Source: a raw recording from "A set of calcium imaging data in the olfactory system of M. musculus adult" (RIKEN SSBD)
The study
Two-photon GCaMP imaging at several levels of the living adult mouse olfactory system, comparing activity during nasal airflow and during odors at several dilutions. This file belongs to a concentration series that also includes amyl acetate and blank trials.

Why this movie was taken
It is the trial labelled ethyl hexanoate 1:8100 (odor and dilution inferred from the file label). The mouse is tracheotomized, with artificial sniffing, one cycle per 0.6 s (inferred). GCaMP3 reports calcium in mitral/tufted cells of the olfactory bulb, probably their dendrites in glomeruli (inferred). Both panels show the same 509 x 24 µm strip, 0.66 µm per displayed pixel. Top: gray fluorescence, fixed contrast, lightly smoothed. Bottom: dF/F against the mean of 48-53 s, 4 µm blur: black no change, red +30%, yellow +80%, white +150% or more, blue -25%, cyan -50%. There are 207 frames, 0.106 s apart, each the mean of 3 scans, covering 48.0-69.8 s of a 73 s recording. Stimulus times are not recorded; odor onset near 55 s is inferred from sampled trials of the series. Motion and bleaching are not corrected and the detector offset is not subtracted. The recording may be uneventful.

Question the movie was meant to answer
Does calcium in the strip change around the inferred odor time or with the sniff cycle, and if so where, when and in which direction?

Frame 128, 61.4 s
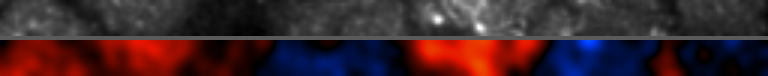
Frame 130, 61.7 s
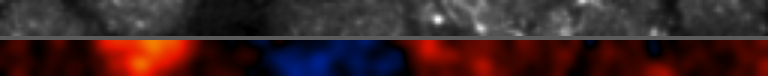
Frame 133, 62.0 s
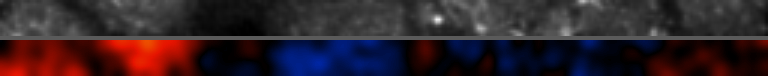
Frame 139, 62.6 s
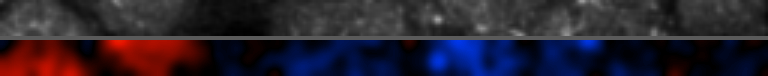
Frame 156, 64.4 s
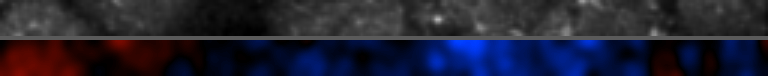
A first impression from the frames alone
The slow glomerulus makes its largest jump as the main glomerulus loses its odor signal. Seen: GCaMP3 in this glomerulus climbs over many sniffs to about +27%, then steps to about +39% near 61.7-61.8 s, while the main tuft falls from about +48% to +14% and on to baseline. The rise fills the whole glomerulus, including spots above +50%, is larger than any earlier sniff increment, and then decays over about 5 s. Known: bulb output cells can show off-responses, and some glomeruli facilitate slowly. Inference: excitation during odor may be held down by inhibition that ends when the odor clears, or falling odor may relieve receptor antagonism or adaptation in this channel. In strong amyl acetate trials the same glomerulus reportedly dips during odor and rises afterwards, so an excitatory drive with a concentration-dependent brake is a testable idea. A late peak of its own slow input remains possible.

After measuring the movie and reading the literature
Neighboring smell unit surges when odor clears
In one mouse's smell center, one unit that had been slowly brightening during a fruity odor made its biggest single-sniff jump just as a strongly responding unit nearby went quiet, and the same unit also brightened at about that moment in all three trials of another odor that had dimmed it, as if a brake had been let go.

Glomeruli are the relay units of the olfactory bulb. Here ethyl hexanoate strongly drives one, while another warms up slowly over many sniffs. The first reader saw the slow one jump as the strong one went quiet.

What could not be tested comes first: there is one ethyl hexanoate trial, no valve record, no change of odor duration and no view of the sensory axons. The cause is therefore inferred.

The event is real in 1 of 1 trials. Per sniff, the slow glomerulus reads 31-32%, 38, 41, then 58% at 61.5 s, and decays in about 2 s (gray). The main tuft starts falling slightly earlier. Nearly every pixel of the glomerulus rises while the adjacent gap and the next glomerulus fall, and the image moves at most 0.2 px. No baseline two-sniff step of 150 reached 13 points. Frame averaging could not produce this, though it limits timing to about 0.1 s. The jump is the largest for a single sniff only; over two sniffs the initial rise is bigger.

The other movies give the best clue. In 3 of 3 amyl acetate trials the same glomerulus is dimmed from the first odor sniff, more at higher dose, its airflow rhythm shrinks, and both recover and overshoot from 61-62 s. The blank step at that time is +5, against +13 to +20. That is seen. That a hidden brake also operates during ethyl hexanoate is inferred.

Several measurements count against a simple story. The steps are similar only in short windows; over four sniffs the ethyl hexanoate step is +3.6 against +15 to +20. It peaks at once, whereas the amyl acetate rises last to 63-64 s. The rise had already begun a sniff or two earlier. Other glomeruli also rise at odor end: the end one in two trials, G5 by over 20 points in two. The main tuft cannot be the only brake, since it stays active in strong amyl acetate while the slow glomerulus is released.

Release of suppression remains the best reading, at about 0.55, with lateral inhibition at about 0.35. Inhibition of the sensory neurons, a concentration optimum passed during clearing, or a late input peak all remain possible.

Off-responses, slow facilitation and dose-graded suppression are known (PMC3578271, PMC4219419, PMC11908152). What I did not find in print is one glomerulus with an off step after both an exciting and a suppressing odor. The source paper could not be read. This is a lead from one glomerulus in one mouse, best tested by varying odor duration.

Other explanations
1. Sensory-neuron inhibition or antagonism ending with the odor. For: Aa nearly abolishes the airflow-locked rhythm; antagonism in sensory neurons is established (PMC7335155). Untestable in M/T signals. About 0.2.

2. Falling concentration passing through an optimum, or relief of overdrive. For: the brief Ehx peak followed by decay fits a passing optimum, and G3 in Aa2700 recovers late after an initial flash and silence. Against: in Aa the slow glomerulus has no initial flash, and its release time does not shift with dose in 3 of 3. About 0.15.

3. Late peak of slow facilitating input, unrelated to offset. For: single Ehx trial, rise already underway, Ehx kinetics unlike Aa. Against: four-sniff plateau, then a one-sniff jump. About 0.1.

4. Valve/airflow transient or field-wide change. For: end, G5, G6 rise a few points together; the blank has slow stimulus-period changes (end, G6). Against: gap and G3 fall; blank step +4.9. About 0.1 as sole cause.

5. Bleed-through from main: rejected, opposite sign.

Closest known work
Nearest opened: PMC3578271 (passages): juxtaglomerular neurons with true OFF calcium responses to isoamyl acetate in vivo, proved by varying odor duration. Same: off calcium rise in the bulb. Differs: interneuron-region cells, not a whole M/T glomerulus, and it has the duration test missing here.

PMC11908152 (passages): M/T glomeruli, suppression that grows with excitation elsewhere, explained by interglomerular inhibition. Same: dose-graded suppressed glomeruli. Differs: 'offset' and 'rebound' returned no passage on release.

PMC4219419 (passages): occasional mitral off-responses, none in nearly 1000 external tufted cell-odor pairs; slow rises during long odor.

PMC8059884 (passages): facilitating and suppressive glutamate input mirrors M/T calcium; favours an input origin.

PMC6397952 (passages): M/T cells signalling concentration decrements (spikes).

PMC7335155 (passages): antagonism in sensory neurons.

PMC3610170 (passages): apparent offset responses from sniff bursts; here the sniff period is fixed at 0.598-0.600 s.

PMC6367436 (not opened; abstract): lateral inhibition is sparse.

Left as new: one glomerulus showing an off step after an exciting odor and after a suppressing one.

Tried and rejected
Motion (<=0.2 px), saturation (0.03%), scatter (opposite sign), whole-field flash (gap and G3 fall), sniff-rate change, baseline noise (0 of 150 two-sniff steps >=13).

Data preparation: there is no projection over depth; each frame averages 3 scans (0.106 s), which limits timing to about one frame but cannot create a rise of about 0.3 s confined to one glomerulus. Excerpting (48-69.8 s) hides any later repeat but not the event. Uncorrected bleaching would lower, not raise, the signal. The offset changes the percentages (29% in colour, 58% in gray), not the sign or time.

Withdrawn after re-testing: a step of equal size across odors in all windows; 'largest' for windows longer than one sniff. Wrong colour anchors in a check replaced by a check. Trial 12 refused. The main glomerulus as sole brake is not supported.

